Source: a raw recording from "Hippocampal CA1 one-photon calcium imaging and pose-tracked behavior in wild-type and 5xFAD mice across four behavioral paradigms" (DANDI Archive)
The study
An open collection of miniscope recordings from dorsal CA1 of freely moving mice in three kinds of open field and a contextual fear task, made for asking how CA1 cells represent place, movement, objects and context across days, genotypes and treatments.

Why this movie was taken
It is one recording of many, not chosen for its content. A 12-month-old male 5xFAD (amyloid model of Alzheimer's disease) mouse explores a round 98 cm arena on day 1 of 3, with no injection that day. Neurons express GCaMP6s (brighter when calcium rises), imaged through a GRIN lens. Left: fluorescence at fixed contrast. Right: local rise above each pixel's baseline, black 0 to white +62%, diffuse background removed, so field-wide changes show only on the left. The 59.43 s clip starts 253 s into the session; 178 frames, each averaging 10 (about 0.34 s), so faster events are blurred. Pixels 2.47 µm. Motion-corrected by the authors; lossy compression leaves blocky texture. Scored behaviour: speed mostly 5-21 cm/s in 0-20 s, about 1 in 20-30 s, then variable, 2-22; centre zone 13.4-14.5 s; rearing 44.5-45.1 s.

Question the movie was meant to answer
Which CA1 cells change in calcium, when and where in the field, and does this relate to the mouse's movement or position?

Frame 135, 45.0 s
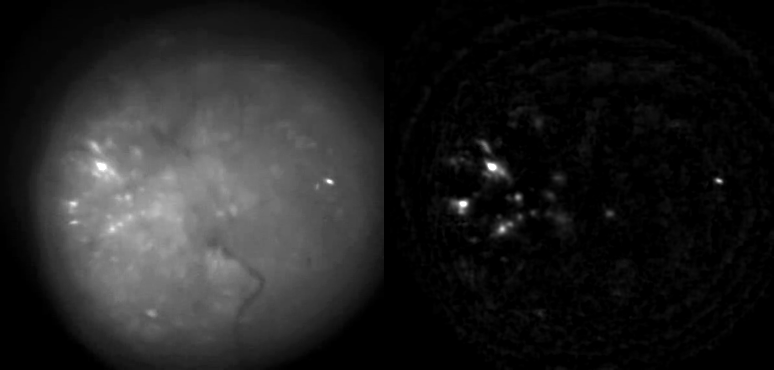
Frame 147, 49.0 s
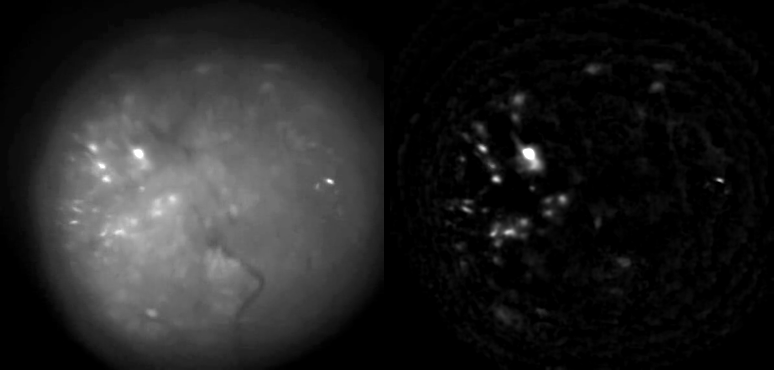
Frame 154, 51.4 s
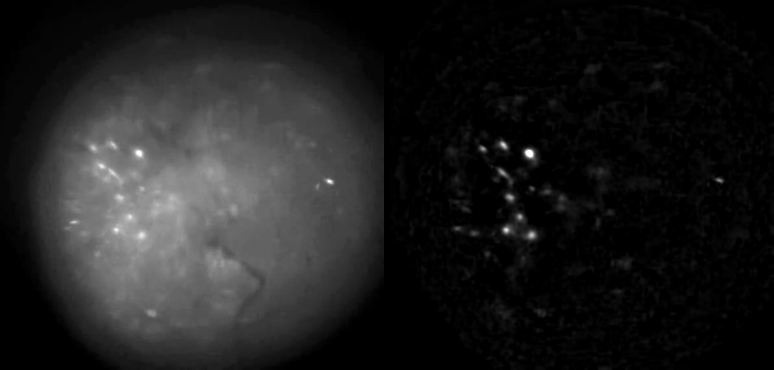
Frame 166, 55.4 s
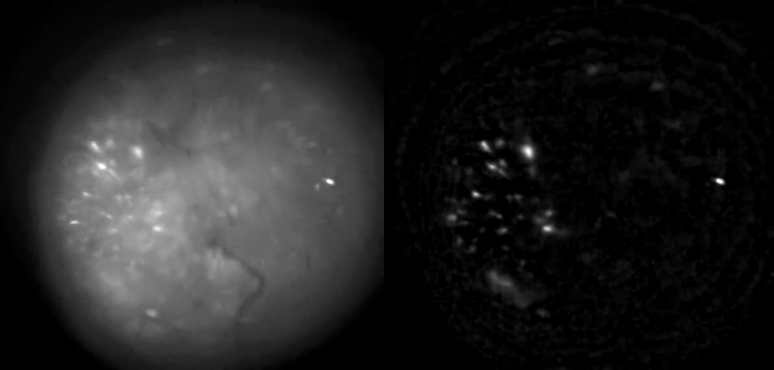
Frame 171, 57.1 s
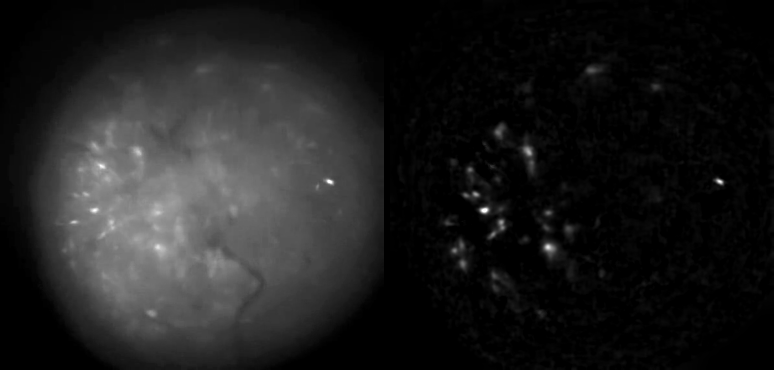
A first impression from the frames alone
The repeated 46-47 s and 57-59 s set also repeats its recruitment order and includes an inner cell with changed gain. Seen: in the first episode the beaded cluster is active by 45.0 s and two row sites by 45.7 s, with the compact spot under the upper pair becoming prominent from 46.0 s. In the second, the beaded element (56.4 s) and a row cell (56.7 s) also precede the strong response of that compact spot (57.8-58.4 s). An inner low cell, weakly raised at 47.3 s, sits at the place of the cell that is strong at 57.1-59.4 s, so the recurrence reaches beyond the edge. The order is not identical: the lower member of the pair is already active before the first episode but joins late in the second. Inference: about 12 s at speeds often near 20 cm/s is of the order of one arena circuit, so a second lap is possible; the unequal amplitude could reflect rate modulation on a shared map.

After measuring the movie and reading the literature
Same brain cells lit twice, order mostly loose
During fast running, an overlapping set of a mouse's hippocampal cells lit up twice about 12 seconds apart, but the order was not reliably repeated and one inner cell was about three times brighter the second time, for reasons this clip cannot settle because the mouse's position is not given.

CA1 cells often fire again when a mouse returns to a place. The tests that this reading needs, arena position, heading and native-rate onsets, cannot be run here. The cause is therefore untested.

What is seen is a repeated set. Seventeen of 113 ROIs rise in both windows against 8.5 expected, and 7 of 42 with the strictest rule against 2.6. The windows were picked by eye, so the fairer figure is the clip-wide one: p 0.008. The recurrence is not unique; 1.7 and 33.6 s share 22 cells. Only four of nine core sites are nearly silent elsewhere; three others have events elsewhere larger than their weaker peak here.

The inner cell is confirmed: 21% then 67% or more, same centroid, footprint r 0.95. Six of nine sites keep their strength, one falls and two rise, of which only the inner cell is secure.

The order claim fails the full tests. Of 36 pairs, 25 keep order, and of 18 pairs that the frame rate resolves, 14 do, p 0.13; rho is 0.33-0.50 for nine sites and 0.40, p 0.11, for 17. Leaving out one site moves rho from 0.31 to 0.83. A nominal p of 0.02 needs two beads dropped after the fact, and the beads have separate histories. A loose early and late block is visible, no more.

A return to a nearby place by another path is my best guess, at 55%. The episodes lie 178-224 cm of running apart, near one loop, and most fast frames lack the set. On the first pass the mouse is by the wall for one second, on the second for five, which could make the gain change without rate modulation. Against it, seven of nine first-episode onsets fall in the middle zone and all nine second-episode onsets in the wall zone. Heading or turning, or true rate modulation, remain open. A 12 s lag is weak over the whole clip.

Could the processing have made it? Baseline subtraction and scaling affect the right panel, but amplitudes and onsets come from the left. Lossy compression and scatter may add weak shared sites. Averaging ten frames blurs order and makes ties. Clipped whites limit gain. The excerpt cuts off the second episode, so its peaks and late joiners may be incomplete. None of these readily makes distinct footprints return.

In other movies, above-shuffle recurrence appears in the same mouse's MK-801 day and in none of four other mice; order repeats in none of five. Nothing here speaks about 5xFAD as a group. The nearest opened paper, PMC10842170, already reports recurring cofiring with unreliable single-cell passes; what remains is one more example.

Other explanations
1. Rate modulation or ordinary pass-to-pass variability at the same place (about 20%). For: six of nine amplitudes are kept while the inner cell rises at least threefold. Against: the path zones differ. Untested: position.
2. Non-spatial state: turning, heading, acceleration, or a sequence after leaving the middle zone (about 20%). For: both episodes are fast; onset zones differ, which weakens a pure place account; correlation with speed 0.39. Against: most fast frames do not recruit the set. Rearing precedes only the first. Heading untested.
3. Motion, crosstalk or saturation (about 5%). Against: sub-pixel shifts, repeated footprints, and recurrence kept with ROIs 10 px apart. For: pairUp is saturated in 96 frames and one-photon scatter may inflate weak sites.
4. A preserved rank order: not supported at p 0.05 in the full sets, but slow frames leave it open.

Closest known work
Nearest opened: PMC10842170 (passages read): mouse CA1 imaging, unreliable discharge across place-field passes, overdispersion and rate remapping cited, recurring cofiring. Same: a set recurs while some cells vary. Different: position measured, two environments, three weeks. Left as new: only one more example, in one 5xFAD mouse, without position.
PMC6802184 (passages read): CA1 states recur cyclically and map to position without using behaviour; linear track, many laps.
PMC8775446 (passages read): GCaMP miniscope on a circular track; fast place fields and track reconstruction; position measured.
PMC12933062 (passages read): no anatomical clustering of CA1 place cells, so the row arrangement should not be read as functional.
PMC13558906 and PMC9314334 (not opened; abstracts): early 5xFAD place coding; shared noise in CA1 code.

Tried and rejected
Motion: rejected for the large shared set. General running signal: rejected. Strict order: tested at three thresholds, with frame jitter, leave-one-out, leave-two-out, resolved pairs and 17 ROIs. Dropping two of the three beads (a choice made after seeing the data, on the idea that they are one unit, which their traces do not support) gives rho 0.61-0.79, exact p 0.08-0.02; not relied on. Regular 12 s lap: not supported. Uniqueness: rejected; windows at 1.7 and 33.6 s share 22 cells, order rho 0.17. Same sites on the MK-801 day: no clear joint repeat (best 0.60 at 22.2 s; mean pair correlation 0.25 against 0.52), but drug and day are confounded.

